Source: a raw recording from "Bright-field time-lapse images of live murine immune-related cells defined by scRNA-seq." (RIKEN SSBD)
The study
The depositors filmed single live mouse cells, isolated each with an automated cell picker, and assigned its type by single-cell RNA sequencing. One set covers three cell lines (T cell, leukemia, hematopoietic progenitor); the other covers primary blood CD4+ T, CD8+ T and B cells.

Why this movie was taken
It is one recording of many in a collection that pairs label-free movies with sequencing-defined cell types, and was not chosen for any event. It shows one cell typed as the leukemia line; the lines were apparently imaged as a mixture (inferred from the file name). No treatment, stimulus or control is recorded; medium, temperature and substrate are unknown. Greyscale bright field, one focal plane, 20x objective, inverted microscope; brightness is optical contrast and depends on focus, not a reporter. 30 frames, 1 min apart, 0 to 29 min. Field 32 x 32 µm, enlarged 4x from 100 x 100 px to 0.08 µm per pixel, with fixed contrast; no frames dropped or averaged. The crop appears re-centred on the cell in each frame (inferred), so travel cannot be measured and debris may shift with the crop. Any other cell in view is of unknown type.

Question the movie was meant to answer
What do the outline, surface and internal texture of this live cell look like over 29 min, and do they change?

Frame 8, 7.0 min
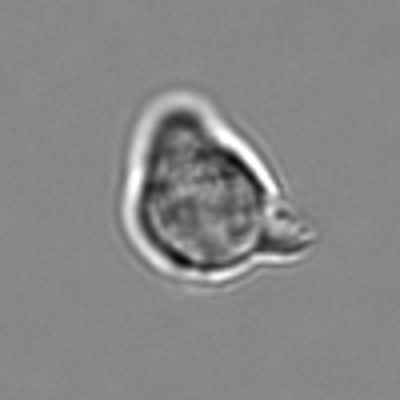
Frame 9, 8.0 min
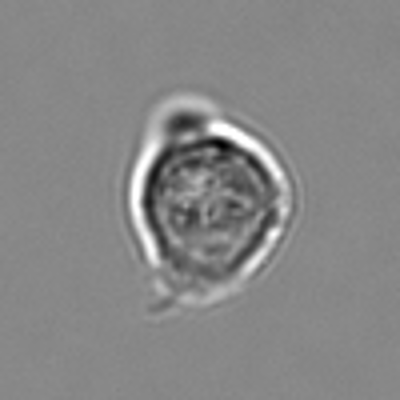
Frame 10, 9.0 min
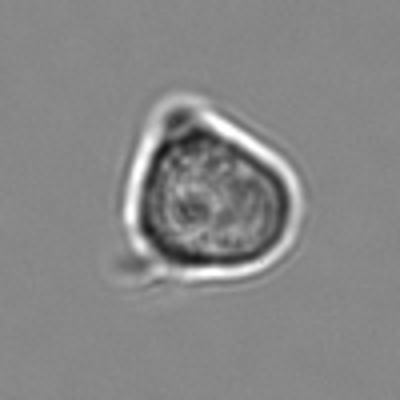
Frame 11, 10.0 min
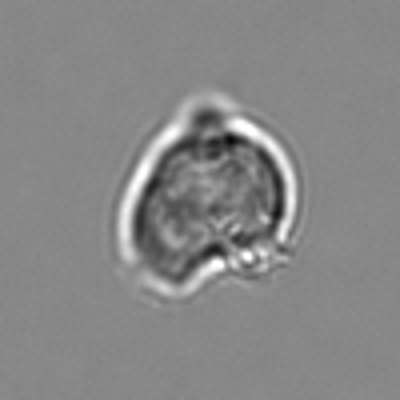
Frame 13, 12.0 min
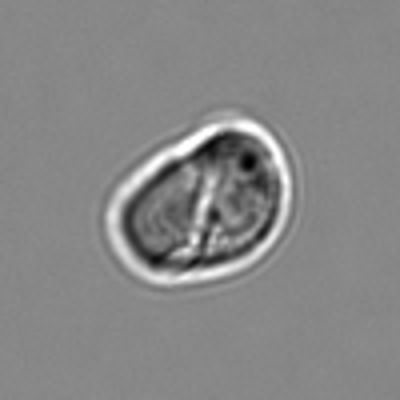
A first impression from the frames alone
The thin fold may circulate: it repeatedly starts on one flank and sweeps round to the other in the same direction. Frames: I estimated by eye the clockwise angle of the pleated process from the dense pole. The runs are about 105, 205, 235° at 7-9 min; 145, 220° at 10-11 min; 85, 155, 245, 255° at 13-16 min; 120, 140, 210, 260, 275° at 17-21 min; and 95-100, 180, 230° or more at 22-25 min. Each run goes the same way, and new ones start on the same flank roughly every 3-5 min. Creases cross the cell's face at 12, 14, 18 and 28 min, as a moving sheet could. The notes call this site-switching. Established knowledge: circulating protrusions ('circus movements') and lateral actin waves are known in other rounded cells. Inference: this cell may have a directional cortical wave with a restart site. Against it: 0-6 min shows no such order, 11 to 13 min and 25 to 26 min break it, two sites coexist at 22 min, and 1 min sampling can alias direction.

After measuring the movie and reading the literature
A moving fold, but no proven circling direction
In one rounded mouse leukemia cell, thin folds change place from minute to minute and lean clockwise in part of the movie (11 clockwise steps to 4), but not convincingly over the whole movie (12 to 8), and one-minute snapshots cannot show whether a fold travels or new folds appear in new places.

The decisive test, following one fold between frames, cannot be run: the cell was filmed once a minute, in one plane, without a label. The whole-movie direction test with my first-listed angles did not reach significance (p=0.15). Everything below concerns one cell.

The cell is rounded, with a dark pole at the top or upper right. Thin pleats, tufts and flaps interrupt its bright rim, scorable in 28 of 30 frames and mainly away from that pole. Unwrapping the rim into an angle-time map shows the fold site jumping from minute to minute, while a dark inner spot stays within 351-53° in all 18 frames from 12 to 29 min. The fold therefore changes place on a cell that is not spinning in the image plane. That is seen.

The claim that folds start on one flank and always sweep clockwise is only partly borne out. I scored angles on frames shuffled, rotated and mirrored at random, though I had seen the movie. From 7 min, 11 steps were clockwise and 4 anticlockwise (p 0.002-0.04 across choices at two ambiguous frames). The best run is 17-21 min: 120, 145, 205, 255, 285°. Of seven backward steps in this span, four land at 115-135°, as a restart flank would give. But the window was chosen after looking. Over the whole movie the count is 12 to 8, and the first 7 min lean the other way. Allowing for choice of window gives p=0.05, or 0.002 if one ambiguous fold at 22 min is chosen differently. Automatic scores lean the same way from 7 min in most versions, are not significant overall, and show no lag-2 signal. Clean simulated circulation gives a far larger bias, but a wave masked in half the frames would usually be missed.

Several sites coexist in 9 of 30 frames by the automatic score, but in only 2 by eye, so coexistence is weaker evidence than it looks. At 17 min a flap stands on the dense pole itself. None of four other cells measured shows a direction, though few have such pleats.

I favour flaps appearing at changing sites with modest bias, and leave a travelling wave open, chiefly for 14-25 min. That flaps grow in place, that they are actin ruffles, and what places them are all untested. Enlargement and re-centring could not create the pleats, but sparse sampling could create an apparent direction.

The record says nothing about it and no paper was found. PMC3914813 already describes lamellipodia appearing in all directions and protrusions travelling round the perimeter; PMC5762918 describes faster cortical waves in stimulated immune cells. Only a one-handed half-circuit would be new, and it is not established. Filming every 2-5 s in 3D with a membrane label would decide.

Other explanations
1) A travelling fold or lateral cortical wave with clockwise preference, including one whose direction is aliased (about 20%). For: runs at 14-16, 17-21 and 23-25 min; 7-29 min p 0.002-0.04; 4 of 7 backward steps landing at 115-135°. Against: 0-6 min leans the other way; whole movie 12 to 8; bias far below a clean simulated wave; 0 of 4 other cells. The sense of motion cannot be read: +60°/min equals -300°/min at this sampling.
2) One large sheet folding over the top or bottom of the cell, seen where it crosses the focal plane (about 10%). For: creases on the face at 12, 18 and 28 min; folds go in and out of focus. Cannot be tested in one plane.
3) Whole-cell rotation in the image plane or an imaging artefact (under 5%). Against: inner spot stays within 351-53° at 12-29 min (not measured earlier with that method); angles are taken about the segmented cell; fold shapes differ between frames.

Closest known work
Nearest opened: PMC3914813 (passages), Formation of Transient Lamellipodia. It states that lamellipodia repeatedly appear and retract in all directions, that protrusions travelling along the cell perimeter have been observed, and that a variety of spreading cells show lateral waves round their circumference (citing Doebereiner 2006, not opened). Same: both readings, site-switching and travel. Differs: cells on flat substrates and a model; here an apparently unspread leukemia cell. Left as new: only a possible one-handed, half-circumference sweep with a restart flank, which is not established here.
PMC5762918 (opened, passages): travelling cortical protein waves with membrane undulation in stimulated immune cells at about 1 µm/s. Differs: ventral cortex, molecular imaging, antigen-stimulated, and much faster than the about 6 µm/min implied by 55°/min at 6-7 µm radius (inference).
PMC9337749 (opened for keywords): bleb review; the one passage returned did not describe circus movement.
PMC8042924 (abstract only): sheet-like ruffles induced by Rac1, imaged in 3D; here uninduced and one plane.
Circus movements in rounded cells are known to me from memory; two searches returned no primary paper on them, so this is a lead, not a test.

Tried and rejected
Whole-cell rotation (inner spot stays put at 12-29 min). Crop or focus as the cause of fold position (angles about the segmented cell): bicubic enlargement and re-centring cannot make pleats or move them round the cell, and no frames were averaged or dropped. What the recording CAN produce is an apparent direction, through 1-min sampling of faster events, and apparent appearance or loss of a fold as it crosses a single focal plane. Direction tested by peak steps, ascents, weighted centroid, cross-correlation at lags 1 and 2, eye scoring with hidden order, and a best-window correction: a clockwise lean from 7 min in most, no robust whole-movie effect. Many tests were run, so single p values near 0.02 should not be taken alone. The automatic score partly picks weak texture when no clear fold is present (large disagreement with the eye at 2, 5, 10 and 29 min); at 10 min there are two sites.

